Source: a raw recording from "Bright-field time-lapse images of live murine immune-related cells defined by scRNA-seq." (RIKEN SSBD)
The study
The depositors filmed single live mouse cells, then isolated each with an automated cell picker and profiled it by single-cell RNA sequencing, which gave the cell its type. One set covers three cell lines (T cell, leukemia, hematopoietic progenitor); another covers primary blood CD4+ T, CD8+ T and B cells.

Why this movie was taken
It is one recording of many in a collection pairing live-cell images with sequencing-defined types, and was not chosen for any event. This cell was typed as leukemia line; the three lines were imaged as a mixture (inferred from the file name). Greyscale bright field, Nikon Ti2-E, 20x objective, one focal plane; no marker, and brightness is optical contrast that depends on focus. 30 frames, 1 min apart, 0 to 29 min. The field is 32 x 32 µm, enlarged 4x to 400 x 400 px (0.08 µm per pixel), with fixed contrast and no frames dropped or averaged. The crop appears re-centred on the cell in each frame (inferred), so travel cannot be measured. No treatment or control is recorded; medium, temperature and substrate are unknown.

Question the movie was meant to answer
What do the outline, size and internal texture of this cell look like over 29 min, and do they change?

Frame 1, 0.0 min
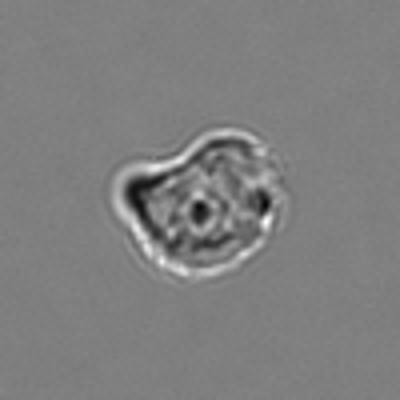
This is a single mouse leukemia-line cell, a blood-lineage cell that needs no firm attachment to survive. A cell of this kind is mostly nucleus, wrapped in a thin cytoplasm of mitochondria, vesicles and granules. Its shape is set by the actomyosin cortex under the membrane: in other leukocytes, myosin tension rounds the cell, while local actin assembly, or pressure where the cortex is weak, pushes out lamellipodia or blebs within seconds to minutes. With no treatment recorded, the movie probes the cell's spontaneous behaviour: whether its outline, size and interior hold steady or are remodelled over 29 min.

At the start the cell is not at rest as a sphere. It measures roughly 14 by 12 µm, with a blunt lobe on one flank separated by a shallow concavity from a rounded shoulder, so its cortex is probably under uneven tension or pushing outward locally. The opposite margin is ragged and faint, which could be a thin ruffling edge or membrane out of focus. The mottled interior reflects organelles and chromatin; the compact dark body near the centre may be a nucleolus, or a vacuole or granule. The mostly continuous boundary and structured interior suggest an intact cell, but one frame cannot show which way the lobe is moving.

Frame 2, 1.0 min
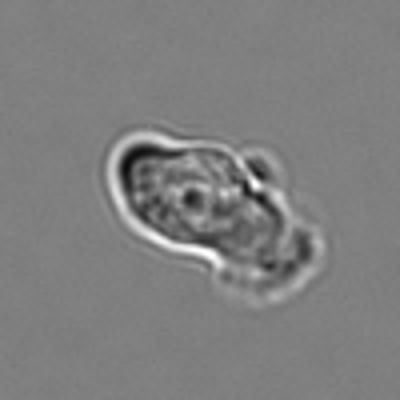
The cell has polarised within a minute, extending one end while the other holds still. It has changed from a compact, lobed form into an elongated body about 19 µm long and 8 to 9 µm across. Measured against the faint fixed texture of the dish, its front advanced about 6 µm and its rear hardly moved. At the front it has spread a low-contrast, irregular fan a few micrometres beyond the denser cell body, on the side where the margin was ragged before, which supports the earlier reading of an active edge there.

The broad fan is probably a thin lamellipodium driven by branched actin assembly. A small round body beside the adjacent flank looks like a bulge, but it lies at the same spot on the dish as a dark patch in the ragged margin at 0 min, so it is probably a stuck particle that the cell is sliding past. The still end has become smooth and rounded, as expected where actomyosin holds the cortex under tension at the rear of a migrating cell. Lengthening with narrowing suggests that cytoplasm was redistributed rather than the cell growing. The compact dark body persists amid the reshaped interior.

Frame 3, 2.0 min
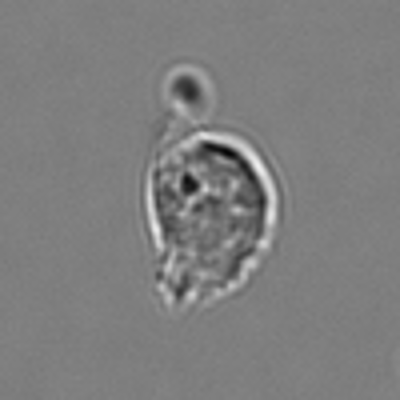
The cell has released its rear and crawled forward, shortening into a broader egg of about 14 by 10 µm. Against the dish, its rear advanced about 8 µm and its front about 6 µm, so the stretched form at 1 min was the extension half of a step. The broad fan is gone, and the body now covers the ground where it lay. The front has a narrow, jagged, folded margin, which suggests ruffling of a thin actin-driven sheet as contraction brought the body up behind it.

Behind the rear, a round knob 3 to 4 µm across is held off the body by a faint, thin neck. It is the particle that lay beside the flank at 1 min, still at the same place on the dish; the cell has moved past it. A strand of membrane that stuck to the particle and stretched as the cell left would explain the neck. The knob could also be a fragment of a cell stuck to the substrate, but a uropod is unlikely, since it does not travel with the rear. The compact dark body, now sharper and angular, lies nearer the rear, so the contents shifted as the cell changed shape.

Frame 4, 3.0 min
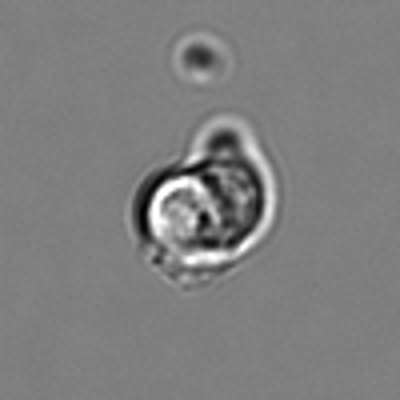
The cell is rounding up by drawing in its rear. Its body has shortened to about 12 by 10 µm; against the dish the rear advanced 3 to 4 µm while the front gained no more than about 1 µm. The jagged front has shrunk to a thin, low-contrast rim outside a smoother, denser boundary. Cortical contraction that pulls the rear up to a nearly stationary front would explain this.

At the rear a smooth, broad-based dome now stands 3 to 4 µm out from the body. It lies inside the ground the cell already covered at 2 min, so it is probably rear cytoplasm left trailing as the shoulders beside it withdrew. A bleb filled by contraction into the vacated space could look the same.

The knob sits apart, with a clear gap and no visible neck, and has not moved on the dish. That fits a stuck particle or fragment left behind, although a thread could be too thin or out of focus to see.

Inside, a rounded domain about 5 to 6 µm across has a strong rim. It could be nucleus, a vacuole or an overlapping lobe; thickening of the rounded cell may exaggerate it.

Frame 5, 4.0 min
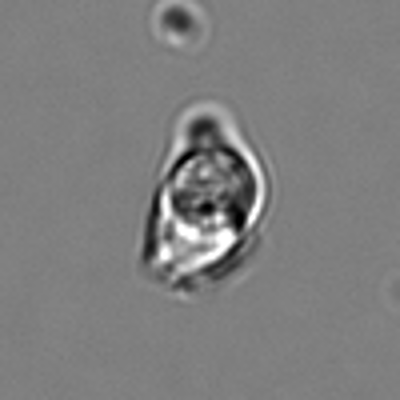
The cell is crawling on, drawing out from its rounded form into a pear about 14 µm long and 9 to 10 µm wide. Against the dish its front advanced about 4 µm and its rear about 2 µm. Where the 3 min margin was a thin rim, it now has a tapering wedge with creases along its edges, which suggests renewed actin-driven spreading there while the flanks contract.

The dome persists at the trailing end, and its flanks now merge more gradually with the body. That makes a brief bleb less likely and a uropod-like tail more plausible, though blebs can last a minute or more. The knob is about 2 µm farther from the dome because the cell has moved away from it; the knob itself keeps its place on the dish.

A round, mottled domain about 7 µm across now lies between dome and wedge, probably the nucleus, with the compact dark body near its wedge-facing edge. The strongly rimmed domain at 3 min cannot be matched to it securely, so that may have been an overlapping lobe.

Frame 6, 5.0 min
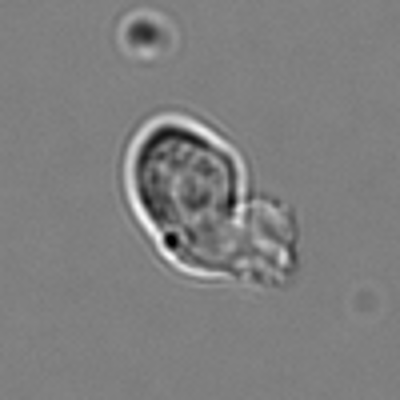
The cell has redirected its protrusion, withdrawing the 4 min wedge and pushing a creased, low-contrast lobe, about 4 to 5 µm wide, from what had been its flank. The narrow dome has merged into a broad, smooth end, leaving a body about 9 µm wide and 17 µm long including the lobe. A shift in actin assembly to a new sector, with contraction elsewhere, probably explains the turn; the folds favour a ruffled sheet over a smooth bleb. The dome's loss weakens the uropod reading.

The knob and a fainter particle shifted together relative to the cell, by about 3 µm, and both keep their places against the texture of the dish. The cell's centre therefore advanced about 3 µm toward the new lobe, while its smooth end nearly held position.

A compact dark body now lies against the cell margin. If it is the earlier one, a nucleolus is unlikely; a granule, vacuole or attached particle fits better. The nuclear boundary suggested at 4 min is no longer distinct.

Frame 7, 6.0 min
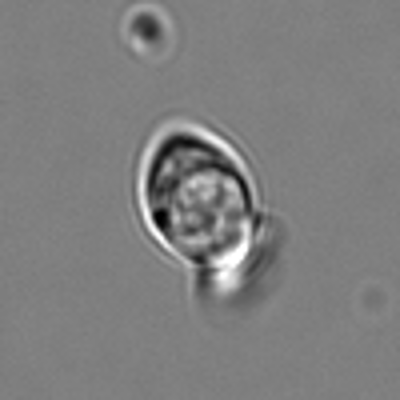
The cell has rounded its main body again, to about 12 by 10 µm, while replacing the creased lobe with a smooth, blurred skirt that reaches some 4 µm beyond the same end. The ruffles have probably collapsed or folded out of the focal plane as contraction drew cytoplasm back; a new bleb or sheet above or below focus could look the same, so the blur alone does not prove retraction. The opposite end has narrowed, making the body egg-shaped.

A round, mottled domain about 6 µm across, with a sharp rim on one side, now lies toward the protruding end. Its size and texture resemble the domain at 4 min, strengthening the nuclear reading, although an overlapping lobe is still possible.

The compact dark body remains at the margin but sits about 2 µm closer to the narrowing end, outside the domain, which fits a granule, vacuole or attached particle. The knob barely shifted relative to the cell, giving no evidence of net advance this minute.

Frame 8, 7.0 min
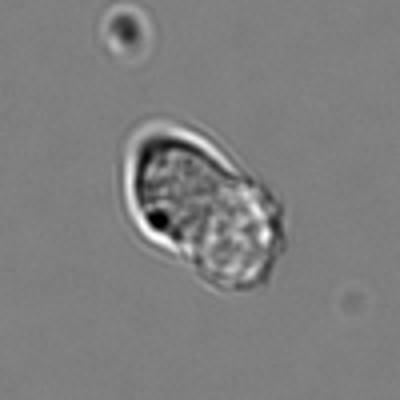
The cell has stretched its dense body again, pouring its contents into the end where the blurred skirt stood and changing from a 12 by 10 µm egg into a body about 16 µm long and 8 to 9 µm wide. The new front is broad, finely jagged and packed with mottled material, so it is more than a thin sheet. Actin assembly at its rim, with contraction behind pushing cytoplasm forward, would explain this. The 6 min skirt was therefore probably a protrusion lifted out of focus, not collapsed ruffles as I favoured.

The knob and the fainter particle both shifted nearly 2 µm relative to the cell but stayed put on the dish. The cell's leading limit along its long axis gained less than 1 µm beyond the skirt, while part of the front swung about 2 µm to one side. The smooth end moved by less than 1 µm. The cell thus filled a protrusion that was already in place, with no rear retraction yet.

The compact dark body, now rounder and just inside the margin near the smooth end, looks more like a granule or vacuole than an attached particle. The mottled domain has lost its sharp rim, leaving the nucleus unresolved.

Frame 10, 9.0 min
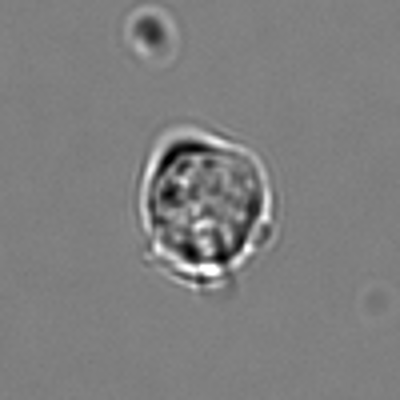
The cell extended fully and then collapsed back, without net advance. By 8 min it had stretched to nearly 20 µm, its jagged front resolving into a clear, blunt lobe and a narrow spike that ended beside the faint particle, as expected if actin assembly concentrated at a few sites. By 9 min both were gone, leaving a 10 by 12 µm rounded body with stronger interior contrast, probably because it is thicker. Only a thin folded rim and a small flank bulge remain, probably retraction folds or a bleb.

Against the dish, where both particles stay fixed, the front advanced about 5 µm and then withdrew about 8 µm while the smooth end stayed put. That end may be anchored, with myosin contraction recalling a poorly adhering front. The cell had crawled about 16 µm in its first 4 min, but its centre has gained less than 2 µm since then, so it is now stalled and probing.

At 8 min, a smooth oval domain, probably the nucleus, filled mid-cell, with granular material behind it. The compact dark body lay at the rear margin then; a more diffuse patch at 9 min may be the same body out of focus.

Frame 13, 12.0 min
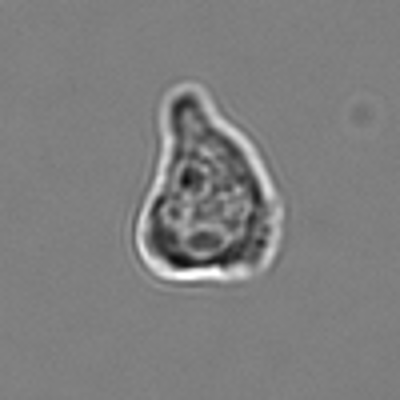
The cell has left its stall and now crawls, with its front extending first and its rear following. By 10 min it had refilled the former front, stretching to about 17 µm, and its rear had already drawn into a blunt, narrow tail. At 11 min the body contracted toward a rounded shape while a thin, folded sheet reached 4 to 5 µm ahead, probably a lamellipodium. By 12 min that sheet was replaced by a broad, smooth end, and the tail had sharpened to about 3 µm wide.

Against the dish, the rear held still until 10 min, then moved about 3 µm and nearly 9 µm in successive minutes, while the front gained 3 to 4 µm in each of the first two minutes and about 7 µm in the third. The faint particle kept its place throughout, so the last jump is the cell's own. This fits release of a lagging, adherent rear under contraction, with the tail resembling a uropod.

The dark body now sits inside a rimmed compartment, favouring a vacuole with contents; a rimmed oval near the broad end could be another vacuole or a membrane fold.

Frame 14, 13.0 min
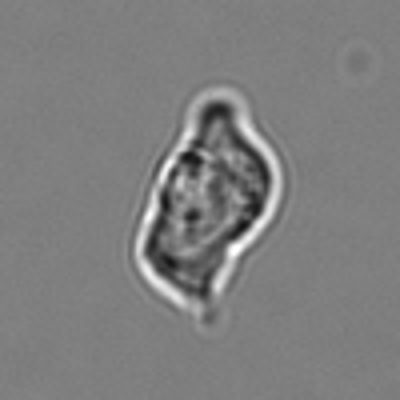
The cell keeps crawling the same way, now with front and rear moving together. Its broad front has narrowed into a blunt lobe about 6 µm wide with a faint tip just ahead, while the body has slimmed and stretched to roughly 17 µm. Against the dish, where the faint particle stays fixed, the front advanced 6 to 7 µm and the tail 4 to 5 µm, so extension and rear retraction are nearly matched. The tail persists as a rounded stub, strengthening the uropod reading.

A shallow notch on one flank separates the front lobe from the body, probably marking the base of a fresh protrusion fed by contraction behind it. The tip could be a small filopodium or bleb, or debris touching the cell.

Behind this lobe, a smooth arc now bounds a large mottled domain, possibly the nucleus. The rimmed front oval is gone, favouring a fold or focus effect. The dark patch near the rear flank has lost its rim, which weakens my vacuole reading at 12 min.

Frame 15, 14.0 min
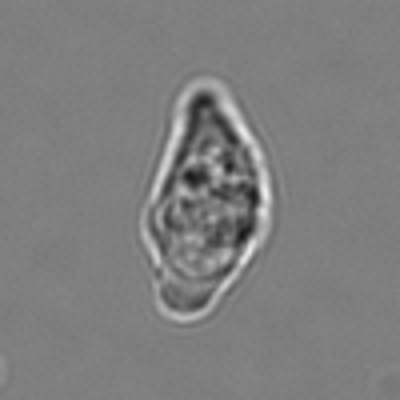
The cell is still polarised in the same direction, and its contents are being pushed forward behind a clear front. It has lengthened to about 19 µm. The shoulder that set off the tail has smoothed into a cone, the widest part has moved toward the front, and the dark patch now lies about 2 µm farther from the tail tip. Rear contraction squeezing cytoplasm ahead would explain all three.

The front is now a smooth cap about 4 to 5 µm wide, nearly free of granules. The arc seen at 13 min persists at its base. Either a bleb or a dense actin lobe could exclude organelles, and the arc could be old cortex or the nuclear edge. The faint tip is no longer distinct, so it was transient, absorbed or left behind.

Against the texture of the dish the front and tail each advanced about 8 µm in this minute, nearly twice the tail's pace in the minute before. That carried the earlier particle out of view and brought two others in at the field edges ahead of the cell.

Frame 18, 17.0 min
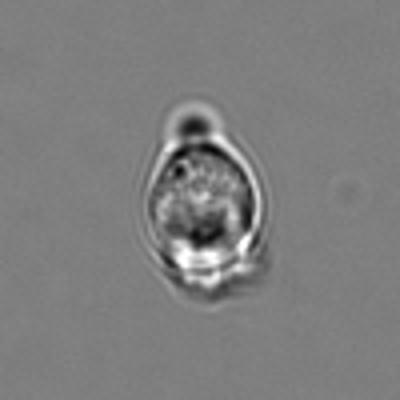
The cell keeps crawling front-first through another cycle of extension and contraction. Its tail advanced about 3, 6 and 8 µm in successive minutes, measured against the dish, where the one particle in view stays fixed. The front gained about 3 µm at first, mostly as a narrow spike, then about 7 µm and about 5 µm, so shortening from 19 to 16 µm came from the rear catching up. At 9 min, by contrast, the front withdrew.

By 15 min the clear cap had been replaced by the spike, and a faint, thin-walled bulge stood outside a continuous flank boundary. Membrane lifted off the cortex would look like this, so a bleb is likely, though a thin sheet remains possible. By 16 min it was gone and cytoplasm had filled a broad new front.

By 17 min the body had rounded behind a folded front, with strong contrast there, partly from thickness or focus. The tail is now pinched into a knob, strengthening the uropod reading; contraction at its neck is my guess.

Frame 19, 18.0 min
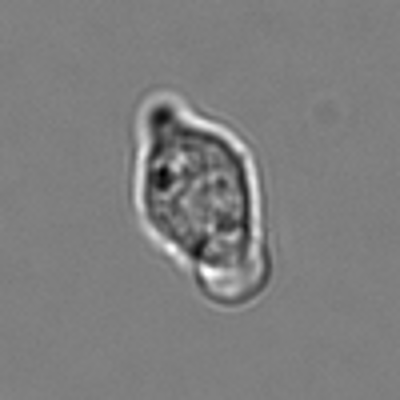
The cell keeps crawling front-first, now pushing out a smooth, rounded cap where the front was folded at 17 min. The cap is about 5 to 6 µm wide and nearly free of granules, and it is set off by a sharp notch, with the edge of the mottled body still visible across its base. That favours a pressure-driven bleb with old cortex behind it, much like the clear cap at 14 min; a dense actin lobe that excludes organelles could look the same.

Against the dish, the front advanced about 7 µm and the tail 5 to 6 µm, so the cell lengthened to about 18 µm as the rear nearly kept pace.

The tail is now joined to the body by a broader neck of continuous cytoplasm. This supports a uropod, but the pinch at 17 min was brief or partly optical, which weakens my guess of sustained contraction there. The dark body stays by the rear flank with a partial bright rim, so a vacuole or granule remains plausible.

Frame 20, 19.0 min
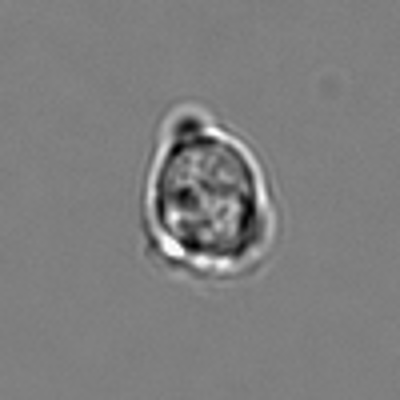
The cell has entered the contraction phase of its crawling cycle, shortening from about 18 to 14 µm and rounding to about 10 µm wide. Against the dish, the tail advanced about 3 µm while the front stayed within about 1 µm of its old position, so the rear caught up and the front did not collapse as it did at 9 min.

The smooth cap is gone, and mottled cytoplasm now reaches roughly 1 µm or more past its old base, behind a broad, folded rim. A bleb whose old cortex broke down and let the contents forward would fit; so would an actin lobe that spread and ruffled.

The knob is again set off by a narrow base, as at 17 min, when the body was also rounded. That recurrence revives the idea of a neck pinched during contraction, though body thickening may exaggerate it. The dark body, now more diffuse, lies farther inside the flank, consistent with internal mixing or a focus change.

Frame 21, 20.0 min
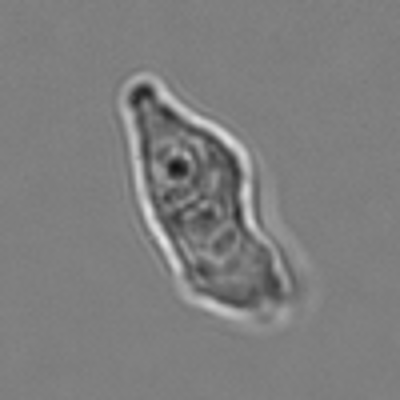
The cell has made its largest single step so far, stretching from about 14 µm to 21-22 µm, its longest yet, while narrowing to about 8 µm. Against the texture of the dish, the front advanced about 20 µm and the tail about 11 µm within the minute, which also carried the last particle out of view. The dark body stays about 7 µm from the tail tip but is now nearly 14 µm from the front instead of 6, so almost all the lengthening lies ahead of it. Front actin assembly with cytoplasm squeezed forward, together with release of the rear, would explain this.

The front is a broad lobe with few granules, and a faint skirt about 2 µm wide follows the concave flank beside it, probably a thin lamella. The knob's narrow base has again opened into a smooth cone. A neck that appears only when the body rounds is more likely a by-product of body shape than the active pinching I revived at 19 min.

The cell's outline now encloses about half as much area again as a minute before, too fast for growth, so it has probably flattened. The dark body is round, about 1.5 µm across and ringed, which again favours a vacuole with contents or a granule, though diffraction could make the ring.

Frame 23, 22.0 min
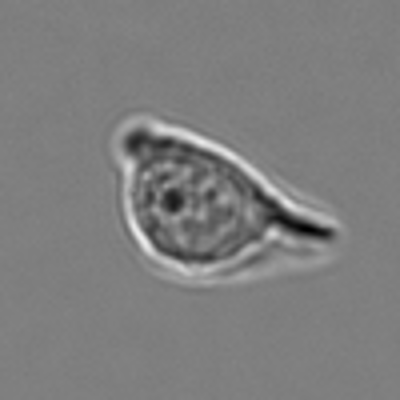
The cell pushed its front out to a maximum, then lost that broad front while turning onto a new axis. By 21 min it measured about 23 µm, with a dense, rounded rear opening into a thin, mottled lobe about 11 µm long. The lobe's ragged, low-contrast edge favours an actin-driven sheet carrying some cytoplasm over a smooth bleb. It had also taken in the area of the 20 min skirt, supporting the lamella reading.

By 22 min the cell had a compact 13 µm body. It advanced into the base of the lobe, while the lobe's far part withdrew. What remains ahead is a dense spike about 5 µm long, turned some 45° from the previous axis, beside a faint veil. The spike is probably the sheet folded and seen edge-on, though a new actin-bundled projection is possible. Against the dish, the cell's centre moved about 8 and then 6 µm, its course bending toward the spike, so this is a turn rather than a failed advance.

The rear followed at 7 to 9 µm per minute and stayed organised: the tail knob persists, notched again as the body rounds, and the dark body remains 5 to 6 µm from it, so polarity was not lost.

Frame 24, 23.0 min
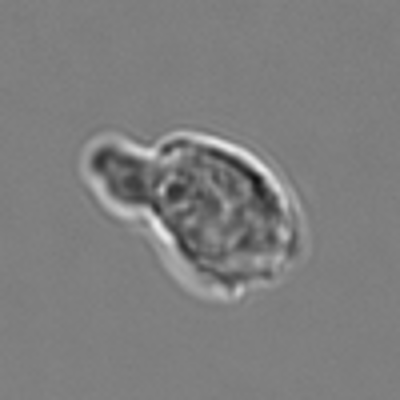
The cell has crawled on along its new axis and rebuilt a broad front, stretching from tail to front to about 18 µm. Against the dish, its centre moved about 11 µm, close to the direction in which the dense spike pointed. The spike is gone. In its place a ragged, folded margin faces slightly toward the side where the faint veil lay, and a pale skirt about 2 µm wide follows that flank. Reopening of a folded sheet by renewed actin assembly would fit, although a narrow projection may simply have been overrun while a new edge formed.

The tail has grown from a short knob into a lobe about 5 µm long and 3 to 4 µm wide, with a sharp shoulder at its base and a dark tip like the old knob. Its tip advanced about 10 µm, nearly as far as the body, so the tail was not held in place for the minute. It was probably dragged behind a slightly faster body, but cytoplasm pushed backward by contraction could also lengthen it. The ringed dark body stays in the main body near the tail base.

Because the constricted base now persists during elongation, my 20 min view of it as a by-product of rounding looks too simple.

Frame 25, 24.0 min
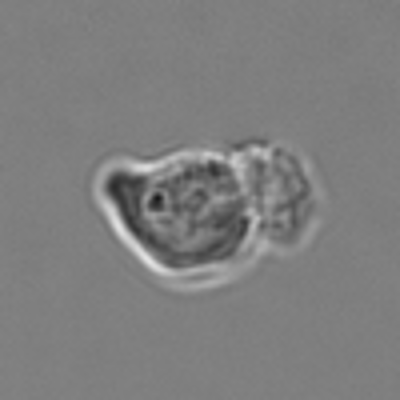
The cell has switched its protrusion to a new sector and drawn its stretched tail back in. The folded edge seen at 23 min has given way to a mottled, low-contrast lobe about 6 µm long and 8 µm wide, pointing some 25 to 30° away from that edge, toward the flank opposite the pale skirt. Notches and a partial body boundary mark its base. Its ragged outline and granular content favour an actin-driven lobe carrying cytoplasm, much like that of 21 min, although a bleb that filled within the minute is possible. On the old side, only a thin, layered rim remains.

The tail has shortened to a blunt cone, and the dark body now lies about 4 µm from its tip instead of 7. Rear contraction probably returned cytoplasm to the body while the front extended, keeping total length near 17 µm. Against the dish, centre and tail both advanced about 4 µm, and the centre shifted toward the new lobe, so the cell kept travelling through the switch. The constricted base I called persistent at 23 min has opened again, so it was brief. The dark body's complete bright ring modestly supports a vacuole with contents or a granule.

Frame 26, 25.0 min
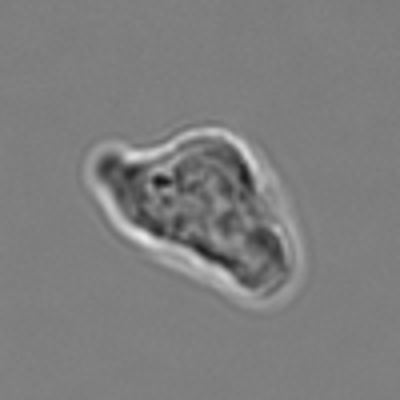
The cell has swung its protrusion back toward the skirted flank it abandoned at 24 min. The broad mottled lobe is gone, leaving a smooth, dense shoulder with only a faint veil beside it. A narrower lobe, about 5 µm wide, now projects some 35 to 40° away, where the layered rim lay. Contraction probably drew in the first lobe while actin assembly in the rim, fed by displaced cytoplasm, built the new one, although the same lobe could have swept sideways. Simple rotation of the whole cell is less likely, since the line from tail to dark body did not turn with the front.

The 24 min switch was therefore brief. Against the dish the cell's centre moved about 5 µm, its course turning some 35° along with the lobe, and the tail followed by about 4 µm. Alternating fronts resemble the competing protrusions by which other leukocytes steer, though nothing here shows a cue.

The rear remains organised: the tail is again a small knob, and total length is near 18 µm. The dark body, still 4 to 5 µm from the tip, now looks elongated beside a smaller spot, so a deformable vacuole or clustered granules fit better than one round granule; tilt or focus could contribute.

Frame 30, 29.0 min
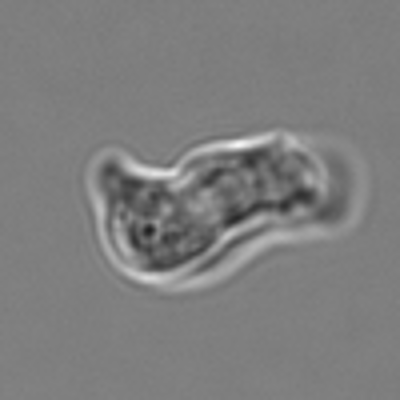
The cell has changed front again while crawling on, collapsing the narrow lobe and building one on the shoulder side it had abandoned at 25 min. By 26 min it had contracted to a rounded body, the old lobe reduced to a blurred projection, probably lifted out of focus. At 27 min ragged folds and a small bulge marked the shoulder flank; by 28 min a mottled lobe about 6 µm wide stood there. Actin assembly from those folds, fed by displaced cytoplasm, is likely. Against the dish, the centre travelled about 25 µm over these 4 min on a nearly straight course, with the tail always trailing.

By 29 min the cell had stretched to about 21 µm. A granule-free cap reaches 3 µm beyond an arc at its base, favouring a bleb ahead of old cortex, though a thin actin sheet is possible.

The tail persists, but the dark body has swung around it, so the cell's contents rotated or flowed. The body's round, ringed form makes the elongation at 25 min look like an orientation or focus effect.

Over 29 min, each large length change was reversed. The outline's area, however, has stayed about a third larger since 20 min; because the increase came within a minute, flattening, perhaps with some defocus, is more likely than growth.

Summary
This leukemia-line cell crawls, repeatedly extending a front and then drawing up its rear. Probably, actin assembly or cortical pressure pushes out the front, and actomyosin contraction moves cytoplasm and recovers the rear. No marker shows these molecules.

Although the view follows the cell, faint texture of the dish and three particles that stay fixed on it reveal its travel: about 125 µm net in 29 min, along a path of about 150 µm. The cell crawled about 16 µm in the first 4 min, sliding past one of those particles. It then stalled until 9 min: it redirected its protrusion at 5 min, and a front built by 8 min collapsed at 9 min while the rear stayed put. From 9 to 19 min it crawled nearly straight for about 51 µm, its released rear advancing 3 to 9 µm per minute. A narrow, uropod-like tail, foreshadowed by a trailing dome at 3 and 4 min, was present from 10 min to the end, while its base narrowed and opened.

The cell made its largest step, about 15 µm, between 19 and 20 min and reached about 23 µm in length at 21 min. It turned some 60° between 19 and 23 min, with a 13 µm body and a 5 µm spike at 22 min. It then switched its front between sectors at 24, 25 and 26 to 28 min while keeping its overall course for another 33 µm. It ended stretched to about 21 µm, with a granule-free cap.

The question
The movie answers clearly for outline, partly for size and texture. The outline changes within single minutes: a compact lobed form (0 min), an egg with a creased lobe (5 min), a tailed, tapering body (13 and 20 min) and a bent, elongated body with a clear cap (29 min). Length varies from about 12 to 23 µm but reverses each time. The area inside the outline rises by about a third at 20 min and stays up, even when the body rounds; the suddenness points to flattening, with some defocus possible, rather than growth. Volume cannot be measured from one plane. The interior stays mottled while its contents shift. Its contrast peaks in compact states (3, 4, 17 min), probably from thickness, and falls from 20 min together with the grain of the background, so that fall is at least partly optical. A compact dark body is often visible, as at 20 and 29 min, but its identity across all frames is not certain. The nucleus is never securely resolved.

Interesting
1. The tail always trails from 10 min while the front switches sectors, especially from 22 to 29 min. Rear identity may outlast front identity, as in neutrophil-like cells, where a myosin-rich rear resists new front signals (PMC8595366). Another leukemia-line cell in the set carries a similar knob, often with a dark granule beside it. Confidence is high for the behaviour, low to moderate for a true uropod. Imaging fluorescent myosin and ERM proteins, with and without ROCK inhibition, would test it.

2. Granule-free caps with an arc at their base (14, 18, 29 min) alternate with ragged, mottled lobes (21, 24 min). The cell may combine blebs with actin-driven protrusions, as some migrating cells do (PMC3989058). Confidence is low to moderate, because dense actin also excludes organelles. Membrane and F-actin reporters at one-second intervals, with Arp2/3 or myosin inhibitors, would separate them.

3. Stretched and rounded states alternate every few minutes. Shortening usually comes from the rear catching up (2 to 3, 17, 19 min), but at 9 min the front withdrew from a fixed rear and travel stalled. Whether the cell advances may depend on which end lets go first. Confidence is high for the movements, low for adhesion as the cause or for a regular rhythm. Faster, longer recordings with adhesion imaging and varied substrates would test it.

